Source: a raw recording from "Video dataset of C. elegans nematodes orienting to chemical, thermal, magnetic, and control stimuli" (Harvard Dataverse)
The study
The authors film groups of wild-type adult C. elegans on agar in chemical, thermal, magnetic or control conditions, and track animal centroids to compare behavioural strategies.

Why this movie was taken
It is one of many repeat assays, and an internal control for the magnetic ones. The coils carry the same current as for a 0.65 gauss field but antiparallel, giving no net field, only any heat or electrical disturbance. Nominally 20-30 day-1 adult N2 worms are placed together in a droplet at the centre of a 10 cm agar square; they can crawl away only once it is absorbed, at an unrecorded time. Single greyscale USB-microscope view, no marker: worms are small bright curves that merge when clumped and may leave or re-enter. Only the central ~36 mm is seen, about 56 µm/pixel (inferred). 360 frames, 5 s apart, about 30 min (inferred; no timestamps). Undulations are not resolved. Assay rotation is unknown. Background subtraction and dimming of static features also dim stationary worms and leave dark halos around clumps. Fixed lines, scratches, dots or crosses are taken as plate features, reflections or pen marks.

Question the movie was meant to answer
How do the worms move and distribute over time with coil current but no net magnetic field?

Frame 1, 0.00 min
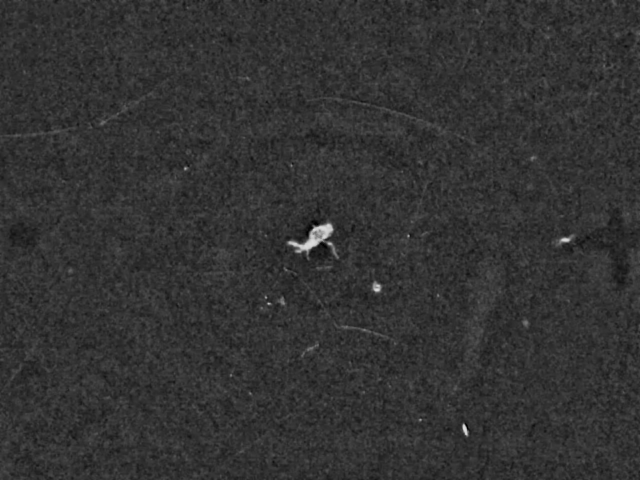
The system is a group of wild-type adult C. elegans, each about 1 mm long, starting crowded together on bare agar. A worm crawls by passing dorsoventral bends along its body-wall muscles, driven by motor neurons in the nerve cord, while the thin water film presses it to the gel so that each bend gains grip. Sensory neurons in the head steer it by altering runs, reversals and turns. In other work, worms taken off food first search locally with frequent turns, then make longer runs and disperse over tens of minutes. Here the antiparallel coils cancel the magnetic field, so the movie asks how the worms spread when only coil heat or electrical disturbance could act on them.

At the start the group has barely dispersed: most visible worms form one merged mass about 2-3 mm across, too dense to count. Capillary force from the last of the droplet probably still holds them, though the liquid edge cannot be seen. Several bodies project from the mass, one about an adult's length, so worms at its margin may be starting to leave. A few separate bright objects lie farther out; they could be early leavers or plate marks, and only later movement will tell.

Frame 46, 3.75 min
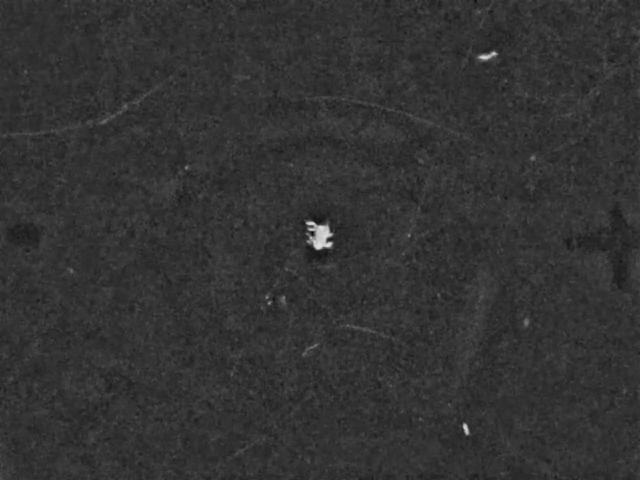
The worms are active, but most still do not disperse. The clump changes outline from one sample to the next and has tightened to about 1.5-2 mm. Its members keep bending and pushing out head or tail ends, so paralysis is unlikely. A remnant of liquid probably pulls them back by surface tension, though entanglement could contribute.

Three worms are free at first. One, already about 15 mm out, crawls off the right of the view at up to 0.3 mm/s by 0.4 min. Another comes from the clump: by 0.33 min it is clear on the left side, circles within 3 mm and touches the mass again by 1.33 min. The third starts as the object 4 mm from the clump's centre. It first runs past the clump at 0.25-0.4 mm/s, then zigzags to the upper edge and turns partly back, ending about 14 mm out. Between runs it makes short spells of little progress, which suggest reorientations. Free worms can therefore crawl vigorously with the coil current on.

These moving outliers were worms; the lower object that never moves is a mark or an inactive animal.

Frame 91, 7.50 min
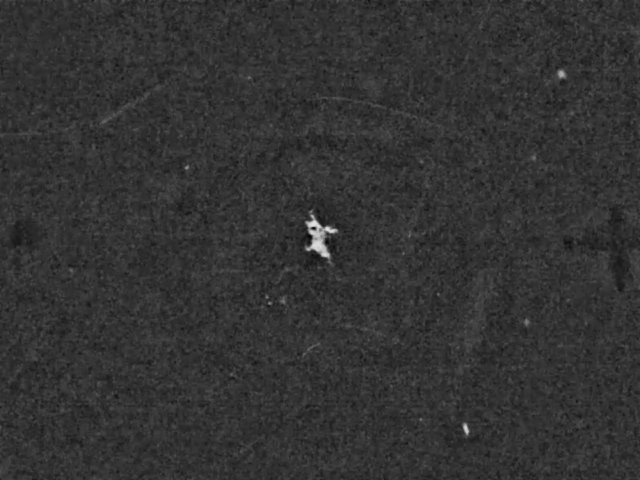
The clump is loosening, but its worms have not yet dispersed. Until about 5 min they stay packed within roughly 1.5-2 mm. From 5.7 min they reach outward, and by 7.5 min the group is drawn out to nearly 3 mm, with gaps inside and bodies projecting from several sides. Probably the last liquid is draining into the agar, so surface tension weakens while body bends gain grip; pushing alone could also stretch the group. No worm is seen to break free.

The one free worm keeps searching within the same outer region, 12-17 mm from the clump. It barely advances at first, then from 4.5 to 5.1 min covers about 8 mm at roughly 0.23 mm/s, with bursts near 0.38. It then makes little progress for almost a minute, tightly curled at 5.08 and again at 5.67-5.83 min, moves a little farther out, heads back at about 0.2 mm/s, and is almost still by 7.4 min. The curls fit omega turns, deep bends that reorient the body, although the held ones may equally be pauses. This run-and-turn pattern resembles local search after food removal and shows no sustained heading.

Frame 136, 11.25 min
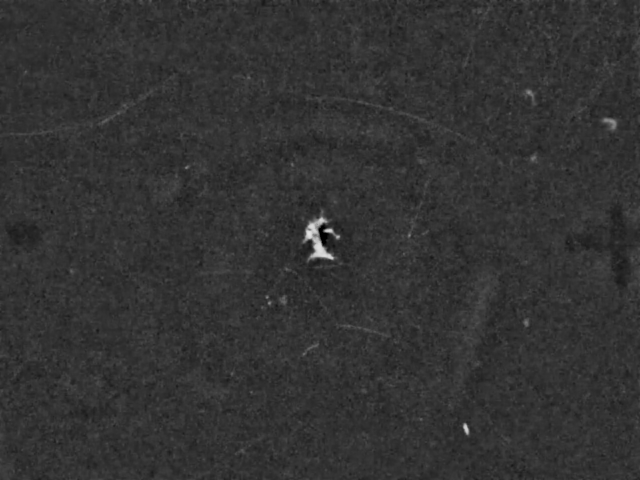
The group still fails to disperse, and the loosening at 7.5 min was not the start of a lasting breakup. Its worms draw back to about 2 mm by 8.75 min, then spread again to about 2.6 mm with open gaps and projecting bodies. Single worms do get out, but both return. One frees itself at 8.75 min, crawls around the clump's right side about 2-2.5 mm from the centre and merges on its lower side by 9.8 min. Another parts from the upper left at 9.9-10.0 min and is back in contact by 10.1 min. Residual liquid could pull them in at such short range, though frequent turns, entanglement or attraction to neighbours would look similar.

In the outer region, the free worm spends long spells curled and nearly still, broken by short bouts at 0.1-0.2 mm/s, which suggests frequent reorientation and pausing. A second worm enters from the right of the view at 10.75 min and crosses inward at 0.25-0.35 mm/s, so more worms are outside the view. The two pass within about 1 mm, and one curls up again right afterward; probably each keeps its own style of movement, though a swap at the pass cannot be excluded.

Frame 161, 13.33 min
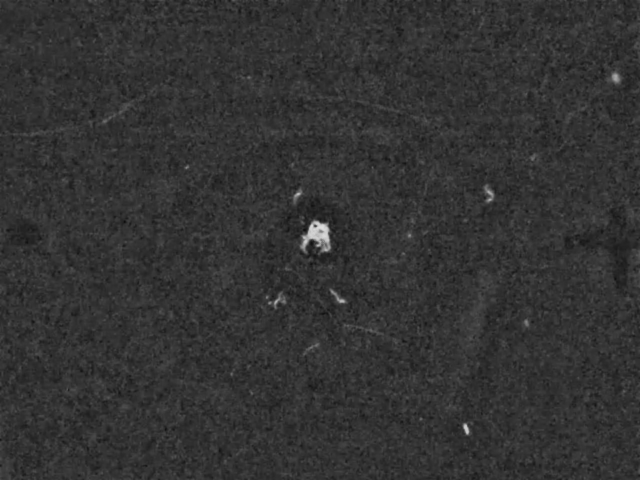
The group has begun to shed worms, though most still stay in the clump. A worm leaves the top at about 11.4 min, lies just outside at 11.58 min, circles to the left and rejoins an arm by 12.08 min. By 12.33 min bodies stretch across about 4.5 mm. The leading animal of the right arm breaks clear by 12.5 min and curves around the clump about 4 mm out, alternating pauses with bursts of 0.15-0.25 mm/s. Two more leave at 13.1-13.25 min, so at 13.33 min three worms lie clear on different sides, 2.5-4 mm from the centre, while the rest contract to about 2 mm. The film at the margin is probably now thin enough for body bends to overcome surface tension at times.

The exits share no heading, so no directional coil effect is evident, though three worms are few. The curving path fits local search with frequent reorientation.

Two worms still roam the outer region. One runs inward at 0.25-0.3 mm/s from 12.3 min, then slows, ending about 10 mm from the clump; the other stays near the far edge.

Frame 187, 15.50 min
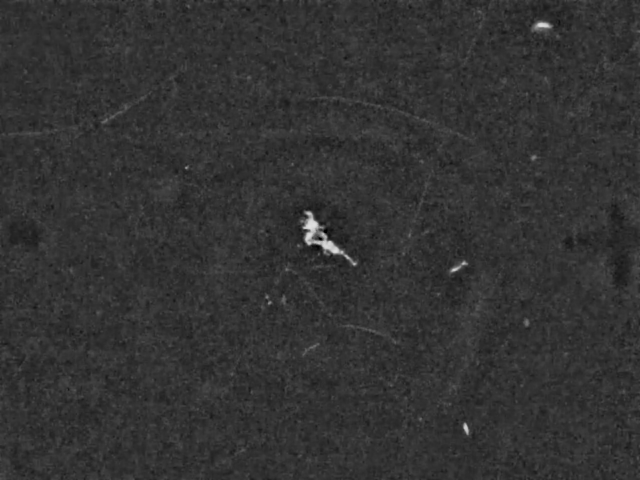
Most worms still hold together, but the clump is now being drawn out along one axis. It stays about 2 mm across until 14.75 min, extends on one side by 15.17 min, and reaches roughly 4 mm by 15.50 min, with one body projecting almost full length from its tip. Probably the outermost worms now grip the agar and crawl outward while thin liquid bridges or entanglement hold the rest; none is seen to break away there.

The earlier shedding is completely undone: all three exited worms return by about 14.4 min. The upper one merges by 13.67 min. Another sits folded about 5.5 mm out for some 25 s, moves to 7 mm, then turns and runs straight back at 0.3-0.37 mm/s. The third skirts the clump's right margin about 2-3 mm from the centre and merges at the same time. Return from 7 mm cannot be a pull from clump liquid, so it reflects a turn by the worm itself, by chance or toward its neighbours.

An outer worm runs inward at 0.2-0.35 mm/s to within about 4.7 mm, passes without joining, and curves away outward. It slows near 14.75-15.17 min and turns partly back, again without sustained heading.

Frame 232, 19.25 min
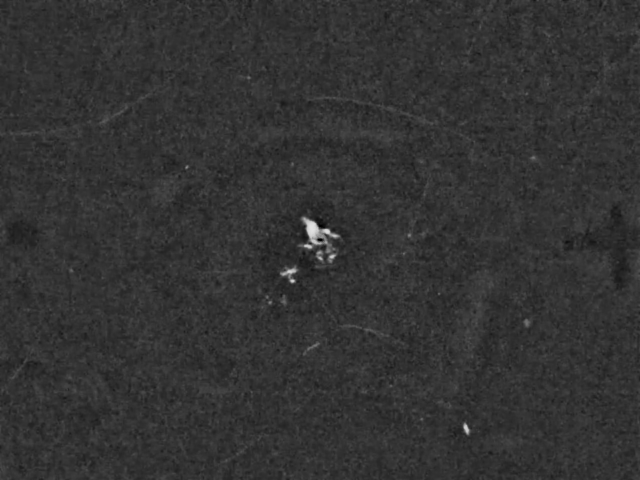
The group is breaking up at its margin, though most worms still cling together. The extension at 15.50 min proves reversible: its outermost body comes clear at 15.6 min, touches the clump again within half a minute, and by 17.34 min the worms have drawn back to about 3 mm. Another worm leaves the upper side at about 16.5 min, gets nearly 5 mm out by 16.8 min, then curves around the clump about 2 mm from its centre and rejoins by 17.6 min. A body frees itself below at 18.3 min and is recaptured within half a minute. By 19.25 min two bodies lie together about 2.7 mm from the centre on that same side, where the clump has opened into separate bodies. They may have left in contact, or still be held to each other by a shared water film, which is now probably patchy.

Free worms make longer excursions. One runs outward about 9 mm at 0.25-0.35 mm/s, reaches the edge by 16.1 min and leaves at 16.5 min. Another stays local until about 18 min, and a second enters from the right at 17.0 min and runs along the upper region. Both reach the upper margin and are gone by 19.1 min, so dispersal exceeds what this view shows.

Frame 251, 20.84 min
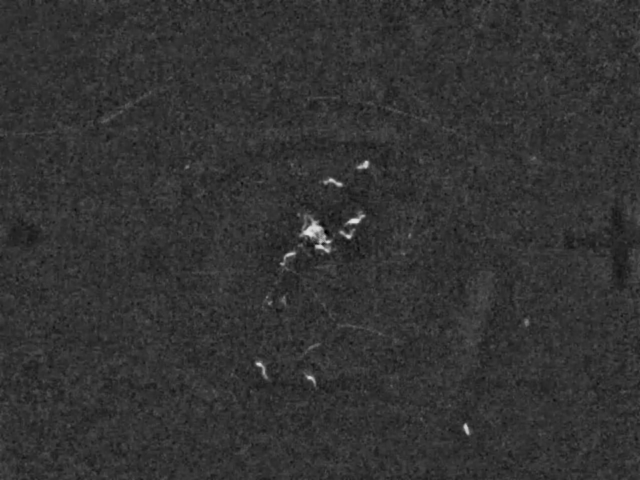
The group is now shedding worms in earnest. The two bodies left in contact at 19.25 min separate by 19.50 min and crawl apart, so whatever film joined them was weak. Others follow on different sides: about five worms are clear by 20.00 min, six by 20.34 min and seven at 20.84 min, compared with three around the clump at most before. The remaining clump, still 2-2.5 mm across, opens gaps and frays. Most likely the film has thinned enough for body bends to overcome surface tension, so worms escape one after another.

Freed worms average about 0.2 mm/s with runs up to 0.35 mm/s, and two reach roughly 8 mm out. Others turn back: of two upper worms almost 5 mm out at 20.59 min, one comes to about 3 mm, and two lower worms 4.5-5.5 mm out at 20.34 min run back and merge with the clump by about 20.7 min. Liquid around the clump cannot plausibly pull from that distance, so these returns reflect steering or random reorientation. Exits in several directions followed by turns still resemble local search, with no evident common heading under coil current.

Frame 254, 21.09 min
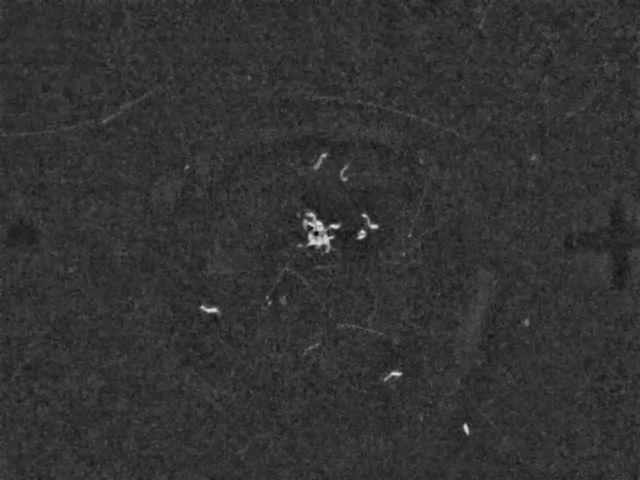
The worms still exchange between clump and open agar rather than simply dispersing. The animal just beyond the clump's edge shortens, swings back and is merged with it by 21.09 min, leaving six clear worms instead of seven. Surface tension could capture it at contact, but it first had to steer or turn back. The clump stays about 2 mm across but opens into gaps with bodies projecting on several sides, so the worms are probably less tightly held.

The two farthest worms crawl at about 0.27-0.35 mm/s in opposite directions, ending about 11 mm apart. They curve around the clump 7-9 mm out, which fits gradual steering more than straight radial escape.

Of the upper pair, one runs sideways, stalls and reorients, then moves outward; the other barely advances and bends into a C, perhaps turning. Two others remain in close contact beside the clump. The worms share no heading.

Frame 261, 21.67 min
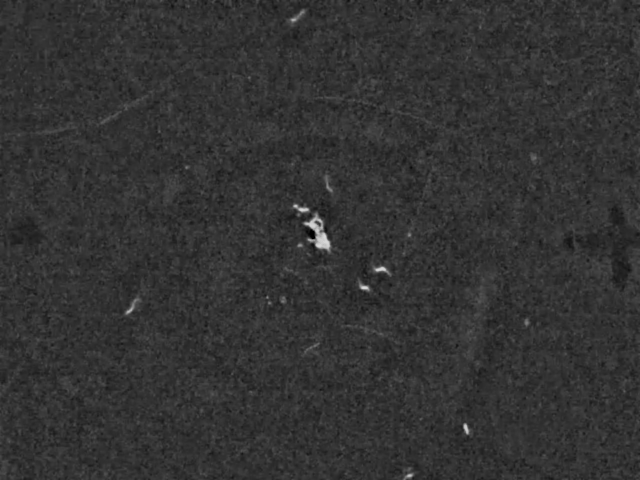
The worms are mixing long runs with turn-backs, so they spread without leaving steadily. One of the upper pair runs outward at about 0.3 mm/s and slows roughly 12 mm from the clump, while its partner dithers 2.5-4 mm out. A worm on the opposite side reaches nearly 13 mm at up to 0.3 mm/s by 21.50 min, then doubles back; another meets the lower view limit and travels sideways there. The nearer right-hand worm also turns back, about 6 mm out. These returns begin well beyond any clump liquid, so reorientation by the turning circuit is the likely cause, as in local search.

At the clump, one of the pair in contact at 21.09 min probably rejoins. A curled body detaches at 21.34 min, merges again, then is clear by 21.67 min, about 4 mm from the centre. Another has just separated on the opposite margin. Adhesion is now probably weak and easily broken. Six worms are well clear, again in different directions.

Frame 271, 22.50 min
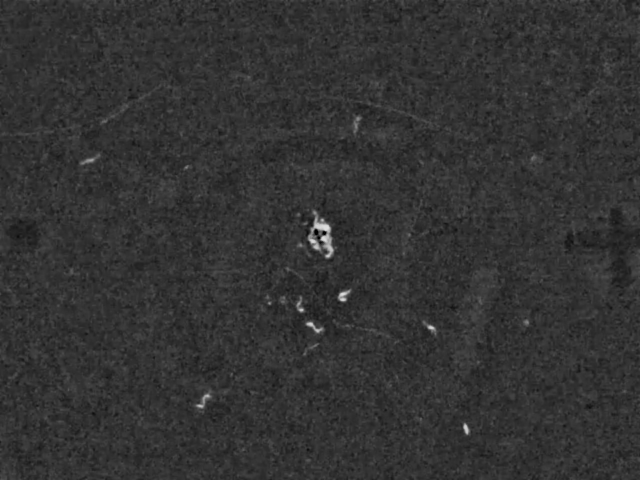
The freed worms now mostly search around the clump rather than escape radially. The uppermost animal turns back, then sustains about 0.3 mm/s along a wide arc 10-13 mm from the clump. The left-hand one curves below it at a similar speed, slows by 22.34 min and doubles back. The worm just above the clump returns and passes along its right margin, within about 1.7 mm of the centre, yet apparently is not captured. Two worms touch below the clump at 21.92 min; by 22.09 min this animal is probably the third beside them, and by 22.25 min all three fan apart. Contact on drier agar therefore does not hold worms together.

As it passes, a body projecting from the same margin comes free by 22.09 min and moves off above, balls up at 22.25 min and heads out at nearly 0.3 mm/s. A swap between these two animals at the margin would look much the same; either way one worm is newly released. Another, below the clump, folds up at 22.34 min. These postures fit omega turns, though the bends are not resolved.

A worm leaves the lower view and this exit replaces it, so about seven remain clear. The residual clump opens into a looser ring, and no shared heading appears.

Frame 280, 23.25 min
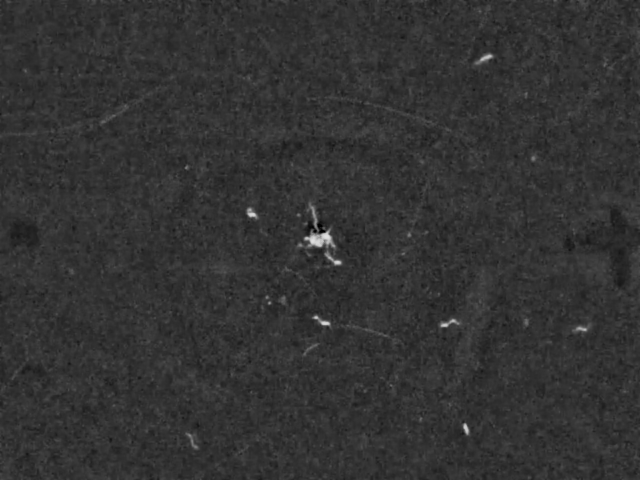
The freed worms are now ranging farther, and even close passes no longer return them to the clump. One of the three below it probably runs past its margin at about 0.3 mm/s by 22.67 min, only 1.5 mm from the centre, then continues to about 4 mm. A simultaneous rejoining and release would look similar. Another comes within about 2 mm, then turns away, so any remaining liquid probably captures worms only at very short range.

Farther out, worms make long runs with reorientations. One leaves the view at 0.2-0.3 mm/s; two others end about 14 and 15 mm from the clump after changing course. A fourth reaches the view limit at 22.84 min and turns back. Their different directions give no sign of a response to coil current.

The clump's open ring collapses to one side from 23.00 min. One body still projects on the vacated side, while another stretches out opposite without clearly separating. These worms are probably crawling while still held by contact or film. Six worms remain clear, with no net new release.

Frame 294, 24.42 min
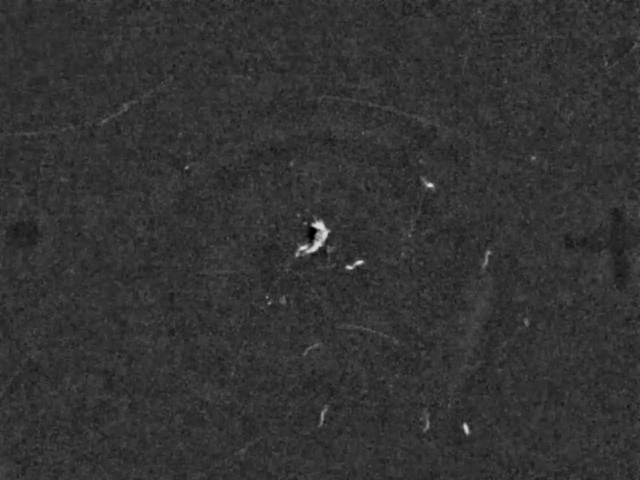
The freed worms keep turning back toward the centre, so dispersal stalls: five are clear at 24.42 min, against six before. The farthest reaches the view edge at 23.42 min, reverses course and ends within about 10 mm of the clump. Another approaches to 3.6 mm, hooks sharply at 23.84 min and runs outward at about 0.25-0.3 mm/s, probably after an omega turn. A third leaves the lower view, and the worm re-entering there may be one that left earlier.

At the clump, one worm probably detaches on the vacated side at 23.42 min while another joins, so release and capture roughly balance. A worm from that side and one from the upper region come within 2 mm of each other at 24.00 min, then part. One, its identity uncertain, runs to about 2.6 mm from the clump. Chance returns during local search would explain this, though attraction to the group is possible.

The residual worms rearrange into a crescent, still held by contact or remaining film. The varied courses again show no shared heading.

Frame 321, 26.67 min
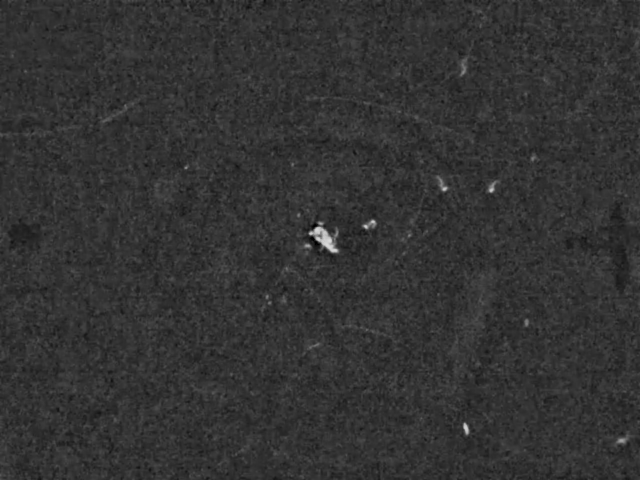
The clump keeps losing worms, but returns and exits from the view hold the number clear at about five. A worm leaves the upper side at about 24.6 min, reaches 5.9 mm by 25.3 min, turns back to 4 mm, then runs outward to about 10 mm. By 25.92 min the remaining worms form a rosette, with at least five bodies reaching outward around a small central gap, and within 10 s two more come clear. One runs steadily to about 7.5 mm; the other curls around the clump's upper side and is still only 3 mm out at 26.67 min. A body extended below withdraws, and the rest draw back into a compact mass about 2 mm across. Mutual attraction is less expected because N2 is a solitary strain in other work, so a thin central film probably still tethers those that keep part of the body in it, although voluntary withdrawal would look similar.

Return continues too: a worm from just below the clump loops around there and merges after 25.50 min. Two others leave at the lower limit. A worm far below runs at nearly 0.3 mm/s to about 20 mm out, near the view limit.

All five free worms now lie on the same side, but their courses have varied and five is few, so this is no clear evidence of a coil effect.

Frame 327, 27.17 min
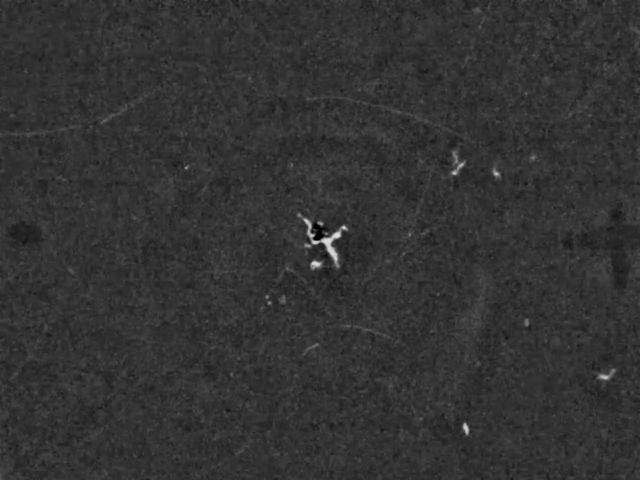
The clump takes in one worm and lets out another, while its tethered animals open out again. The worm beside it at 26.67 min runs in at roughly 0.27 mm/s and is merged by 26.75 min. Within 10-15 s the compact mass becomes a branched chain 3-3.5 mm across, vacating part of its old site. Contact from the newcomer might have roused the others, but similar openings occurred before. One body extends below, looks separate by 27.00 min, then folds up about 1.5 mm from the centre, perhaps turning; it may yet be recaptured. Thin arms still joined at a hub suggest a small remnant of film or entanglement holding only part of each body.

Farther out, the upper worm reverses course and comes down at about 0.25 mm/s, touching another that had looped locally. A worm leaves beyond the lower right and one, plausibly the same, re-enters by 27.09 min. These turn-backs still fit local search. The new release lies on a different side, weakening the one-sided pattern at 26.67 min.

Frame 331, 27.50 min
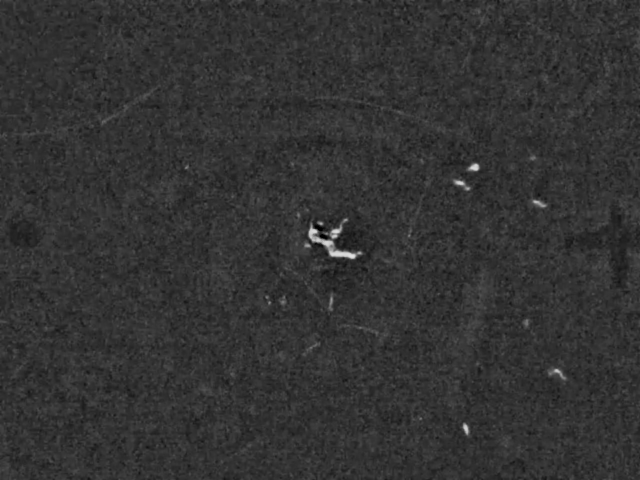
The clump re-contacts the worm it had just released, yet one still gets away. The animal folded below it touches the lower arm at 27.25 min. A worm then extends downward from there and is clear by 27.42 min, ending nearly 4 mm from the centre at 0.13-0.2 mm/s. If it is the same animal, any film at the arm's tip was too weak to hold it; a swap with a clump member would look identical.

The lower arm swings sideways and lengthens to about 1.7 mm by 27.50 min, while the upper-left arm withdraws. Being longer than one adult, that arm probably contains overlapping bodies crawling outward while still anchored at the hub.

The upper pair parts by 27.34 min, but both worms stay within about 1.5 mm while bending sharply and drifting outward; similar local turning explains this without attraction. The worm nearby runs away at 0.15-0.25 mm/s. The lower-right one stalls, then crosses about 2 mm in the last 5 s. Five remain clear, with no shared heading.

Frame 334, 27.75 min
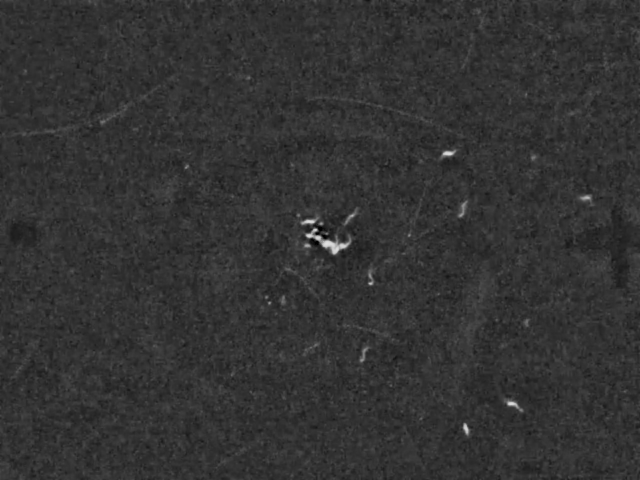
The clump releases another worm, and now release outpaces return. The long arm at 27.50 min did contain overlapping bodies: within 5 s its leading animal is clear and the rest have shortened back toward the hub. The freed worm gains only about 0.35 mm over the next 5 s, then heads off nearly at right angles at about 0.3 mm/s. It probably reorients once free, since any clinging film should resist the leaders' forward motion rather than redirect it so sharply. On the upper margin a second worm appears to part from its neighbours by 27.75 min, still close enough to be recaptured. Six worms are clear, perhaps seven.

The earlier release below zigzags to nearly 7 mm from the centre at about 0.3 mm/s. One of the upper pair compacts at 27.67 min, then runs back toward the clump's level, consistent with an omega turn. Its partner drifts the other way, so their closeness was probably incidental. Headings remain mixed.

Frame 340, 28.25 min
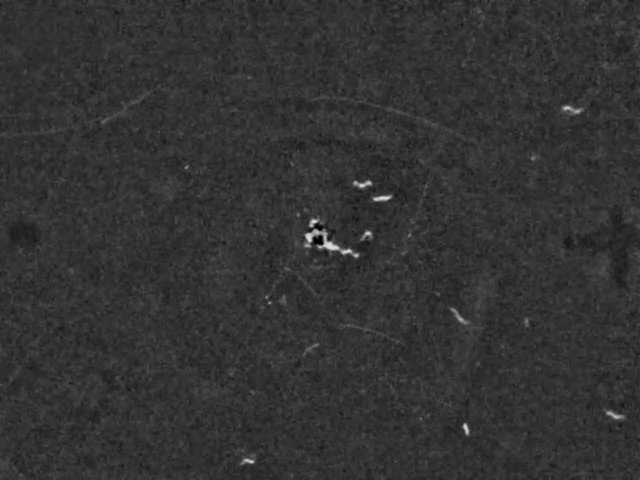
The clump keeps losing worms faster than it regains them, and the freed ones separate readily. One worm crawls away from its upper side, and a second follows at about 0.3 mm/s and lies alongside it by 28.00 min. They stay in contact for about 10 s, then part about 4 mm from the clump's centre, so no lasting adhesion holds them.

Release is still reversible: the worm probably freed from the long arm doubles back and reaches the clump's lower side by 27.92 min. It slides along the arm and apparently joins it, while another body peels off by 28.25 min, though the two could have swapped identities. The remaining worms form a tighter hub with a roughly 2 mm chain, probably held by overlap or residual film.

Farther out, worms run at about 0.2-0.35 mm/s, one leaving the view and another ending nearly 20 mm away. Two curve onto new courses, so run-and-turn search continues as the group spreads. Seven are clear, with no shared heading.

